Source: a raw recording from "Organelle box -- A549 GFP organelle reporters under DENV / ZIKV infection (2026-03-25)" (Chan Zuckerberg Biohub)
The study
Live A549 human lung adenocarcinoma cells, each well carrying one GFP-tagged organelle marker (NPM1, H2BC21, ACTB, SLC3A2 or G3BP1), were imaged in 3D every 6 h on a spinning-disk confocal in two uninfected wells, a Dengue-virus well and a Zika-virus well.

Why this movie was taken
It is one field of a collection comparing organelle reporters with and without infection, and was not chosen for what it shows. This is Dengue well C5 (9 fields with this marker; fields may overlap and are not independent replicates). Left: GFP-tagged G3BP1, a marker for stress granules, as a maximum projection that may not span the full cell depth, gamma 0.7, fixed contrast; the brightest parts can saturate. Right: label-free phase, one plane. Scale 0.353 µm per pixel. Four frames: 0, 6, 12 and 18 h after the first, which was taken a few hours after virus addition; dose not given. No channel reports which cells are infected. Cells can move, divide or detach unseen between frames. Bleaching, drift and focus are uncorrected.

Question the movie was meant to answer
Do the distribution and brightness of G3BP1-GFP, and the cells' number and shape, change over 18 h in a Dengue-virus well, in which cells and when, and how does this compare with uninfected and Zika-virus fields?

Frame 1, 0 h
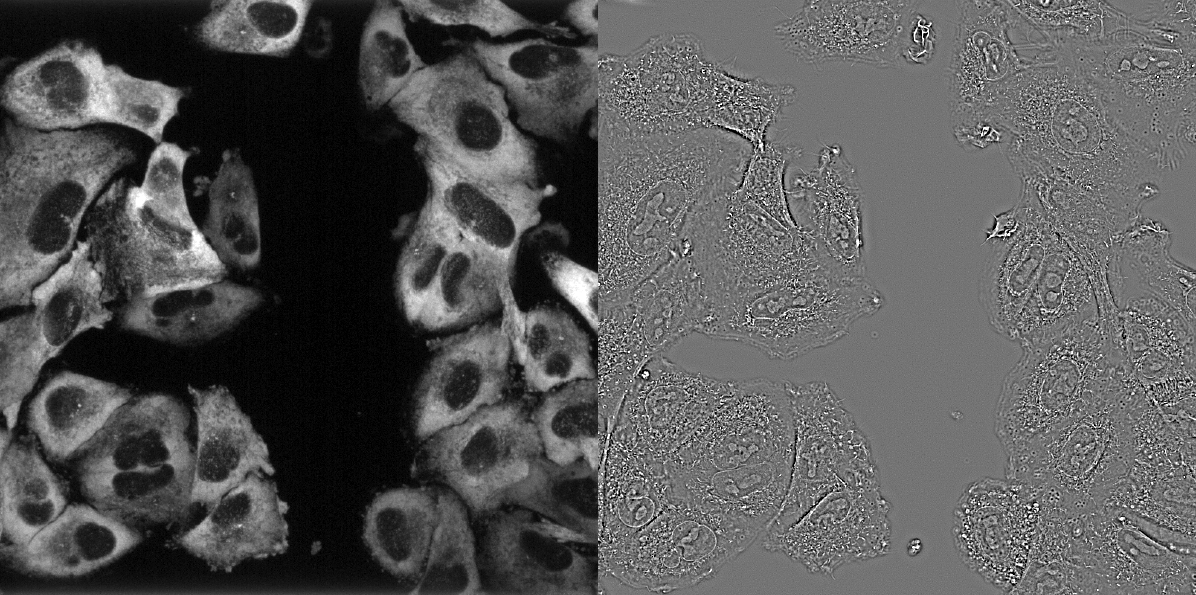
These A549 epithelial cells carry G3BP1, a cytosolic RNA-binding protein, as a GFP fusion that reports how the translation machinery is faring. While ribosomes are busy, G3BP1 stays dispersed. When stress kinases such as PKR phosphorylate eIF2α and initiation stalls, untranslated mRNA is released and G3BP1 condenses with it into stress granules. Dengue replicates its RNA on remodelled ER membranes, and in other work it often limits granule assembly (PMC6613768). Its noncoding RNA also binds G3BP1, which was shown to blunt translation of interferon-stimulated mRNAs (PMC4081823). Diffuse G3BP1 therefore cannot by itself tell an uninfected cell from an infected one.

A few hours after virus addition, the cells show no widespread stress-granule response: G3BP1 fills the cytoplasm and is largely excluded from nuclei. A few cells hold one or two small bright spots, some beside the nucleus, as in the two cells bordering the gap. Cells in uninfected wells hold similar spots, so these are probably a baseline feature rather than a viral response. Brightness differs between neighbours, probably through reporter expression and cell thickness. The cells are mostly spread and adherent, in two islands separated by open substrate they could migrate into; one cell at the lower gap edge is crowded with refractile vesicles. Several have lobed or multiple nuclei, which is common in this aneuploid line and not evidence of infection. Which cells are infected is unknown.

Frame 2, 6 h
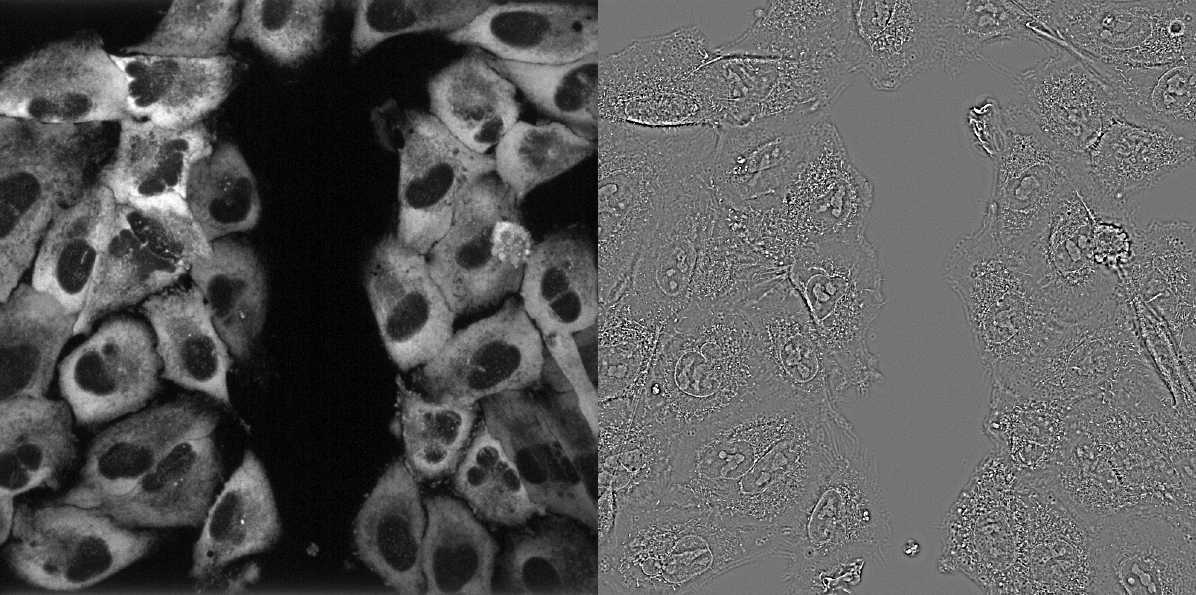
Over these six hours the epithelium mainly reorganised and spread, with no widespread stress-granule response. Cells of one island have filled the notch in its margin and the two islands have drawn closer, most clearly at one end of the gap, probably through lamellipodial crawling and spreading. Division could have contributed unseen.

G3BP1 remains mostly dispersed in the cytoplasm, so most cells have not gathered it into large granules. The two dimmer cells at the gap edge, probably the same pair as before, still hold only tiny foci: several beside one's indented nucleus and a single elongated spot in the other. This recurrence at low number argues against a newly triggered, cell-wide response. Several brighter neighbours show deeply lobed nuclei, but shape alone does not reveal infection.

One small, rounded, granular body now lies against a cell in the opposite island. Its rough outline suggests a dying cell or fragment more than mitosis, and a single case cannot be attributed to Dengue.

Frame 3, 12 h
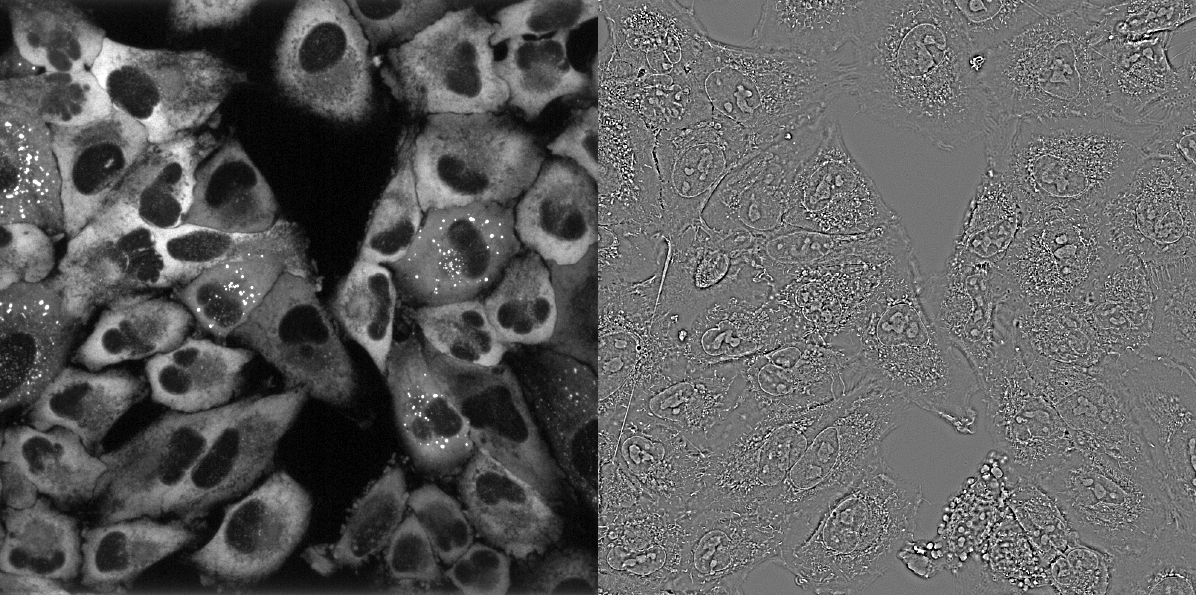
G3BP1 has condensed in a subset of cells, the first strong response in this field. About six scattered cells, in both islands, now hold many bright round puncta, while their immediate neighbours keep G3BP1 dispersed. In one cell of the island across the gap, small puncta crowd beside the nucleus and larger ones lie farther out, in smooth cytoplasm, as if G3BP1 had been drawn out of the diffuse pool. Fields from both uninfected wells show no such cells at this time, so hours in culture and imaging alone do not explain it.

This mosaic suggests a trigger inside individual cells rather than a stress shared by the well. Viral double-stranded RNA activating PKR is plausible, giving stress granules: in Dengue-infected A549 cells elsewhere, eIF2α phosphorylation rose only after 12 h of infection (PMC10653888). RNase L is equally plausible, since Dengue often activates it in A549 cells (PMC8177694) and its activation makes small G3BP1-containing bodies (PMC7008361). This marker cannot separate the two or show who is infected.

Migration and spreading continue, and thin lamellipodia of the two islands already touch midway, although the cell bodies remain apart. The vesicle-rich cell at the lower gap edge, present since the start, now bears much larger refractile blebs, as does a neighbour. It may be stressed or dying, but it holds no bright granules and similarly studded cells occur without virus, so nothing links this to Dengue.

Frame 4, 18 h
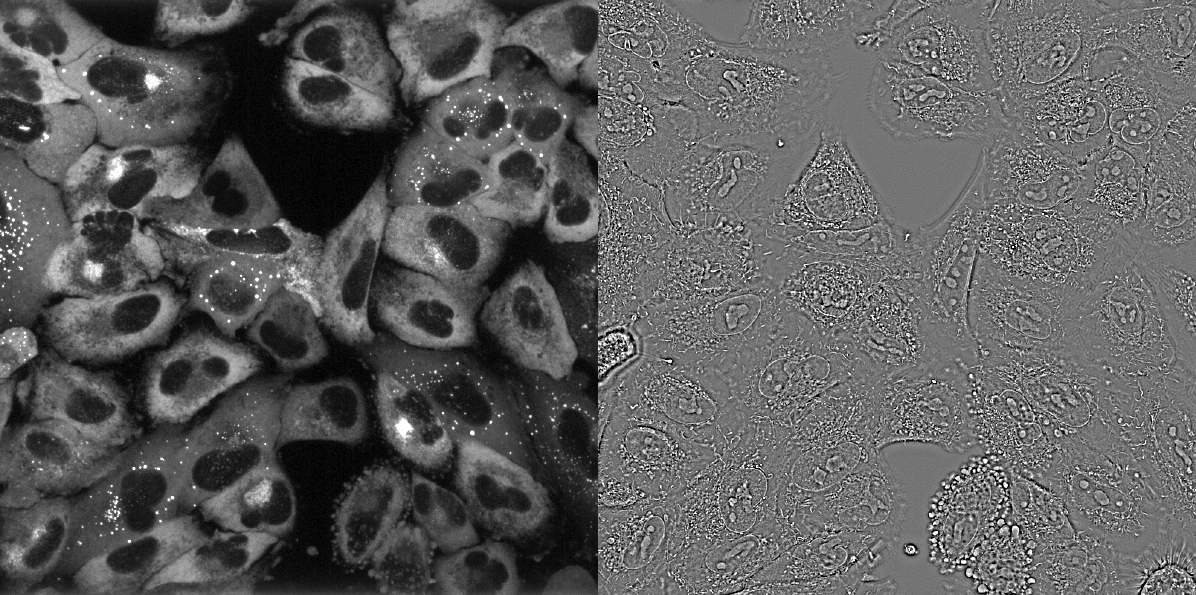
G3BP1 condensation has spread to more cells and now takes several forms. The large binucleate cell of one island and a broad dim cell across the gap, both diffuse at 12 h, are now sprinkled with puncta. The punctate cell beside the gap keeps its granules, now more dispersed, so condensation there either persists or recurs. At least five cells concentrate G3BP1 in a compact juxtanuclear patch, including the cell with the flower-like nucleus, which had no such patch at 12 h. In an upper cell that gained a patch and scattered puncta, the diffuse pool has roughly halved, consistent with recruitment from it, though flattening could contribute. Across the gap, what is probably the punctate cell at the lower gap edge has exchanged most of its puncta for one bright patch, so the two forms may be successive states. An elongated neighbour of the first gap-edge cell has changed from mostly diffuse to coarse clusters.

The patches could be G3BP1 at viral replication membranes, which converge beside the nucleus in other work (PMC10754076) and where G3BP1 was found in Zika-infected cells (PMC6613768), or granules gathered near the centrosome or in an aggresome. The asynchronous spread fits infection advancing at different rates, but infection is not labelled.

The islands' cell bodies now meet midway. Above the gap, two closely apposed cells lie where one was, probably after division. A rounded, refractile cell at the field edge contains many puncta, so condensation and rounding coincide in at least one cell. The blebbed cells remain attached with diffuse G3BP1, so they have probably not lysed.

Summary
G3BP1 stays dispersed in the cytoplasm while translation runs. It can condense with untranslated mRNA when initiation stalls, or into RNase L-dependent bodies when RNA is cut. At 0 and 6 h, nearly all of these A549 cells kept G3BP1 diffuse, with only a few tiny foci like those in uninfected wells, so any early infection had not triggered widespread visible condensation. By 12 h, about six scattered cells held many bright puncta, beside neighbours that stayed diffuse. By 18 h, more cells had responded and the forms had diversified into dispersed puncta, coarse clusters and compact juxtanuclear patches. This staggered, cell-by-cell course, absent from the uninfected fields examined, fits an internal trigger, such as viral RNA sensed by PKR or RNase L, better than one stress shared by the well, but infection was not labelled. Meanwhile the two islands spread and crawled together, touching by thin lamellipodia at 12 h and by their cell bodies at 18 h, so the epithelium stayed motile. A vesicle-rich cell present from the start blebbed heavily from 12 h without bright granules.

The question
Largely answered for distribution. G3BP1 is diffuse at 0 and 6 h, punctate in a minority at 12 h, and punctate, clustered or patchy in more cells at 18 h, with responders in both islands. Compact bright foci number about 50 at 0 h and 40 at 6 h, then about 160 and 250. One field from each uninfected well stays diffuse for all 18 h, with a low, flat count of foci. Two Zika fields develop the same puncta and patches, with punctate cells already visible at 6 h, and a second Dengue field responds at 12 to 18 h. The response therefore accompanies virus in these fields and is not Dengue-specific; earlier Zika onset may reflect dose or the few fields compared, and each virus has only one well. Average brightness over cell-covered area shows no clear virus-linked change (about 11% lower by 18 h here, 4% lower to 6% higher in the uninfected fields), with saturation and bleaching uncorrected. Cells cover more of the field in every condition, from about 65% to 86% here, so there is no sign of net cell loss; migration into view and division cannot be separated. Most cells stay spread; the exceptions are the blebbed cells, a rounded, granule-bearing cell at the field edge at 18 h, and a rounded cell with smooth G3BP1 that resembles the mitotic cells of uninfected wells. Whether responders are infected is unknown.

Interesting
1. G3BP1 adopts distinct architectures. Dispersed puncta often lie in smooth cytoplasm, whereas several cells with a juxtanuclear patch keep a brighter diffuse pool, and some show both. One cell at the gap edge probably passed from puncta at 12 h to a patch at 18 h, so these may be stages of one response rather than separate fates. They could be stress granules or RNase L bodies versus G3BP1 at replication membranes or an aggresome. The forms are clear; their identities are speculative. Co-stain for dsRNA, NS3, eIF3, PABP and γ-tubulin, and compare PKR and RNase L knockouts.

2. At 18 h, neighbouring nuclei in the upper part of the island across the gap lie among puncta. This could reflect local viral spread, sister cells inheriting infection, or a multinucleate cell. Confidence is low, as cell borders are unclear and cells there cannot be followed across the six hours. Image every 10 minutes with a membrane label and an infection reporter.

3. Deeply lobed nuclei were present at 6 h, before widespread condensation, and also occur in uninfected wells; one flower-like nucleus had a patch beside it by 18 h. The lobes probably are not caused by condensation, but an indentation around the centrosome could collect G3BP1. Confidence in any link is low. Score nuclear shape against patches in all wells, and depolymerise microtubules: flavivirus replication compartments gather beside the nucleus without them (PMC10754076), whereas an aggresome should not.

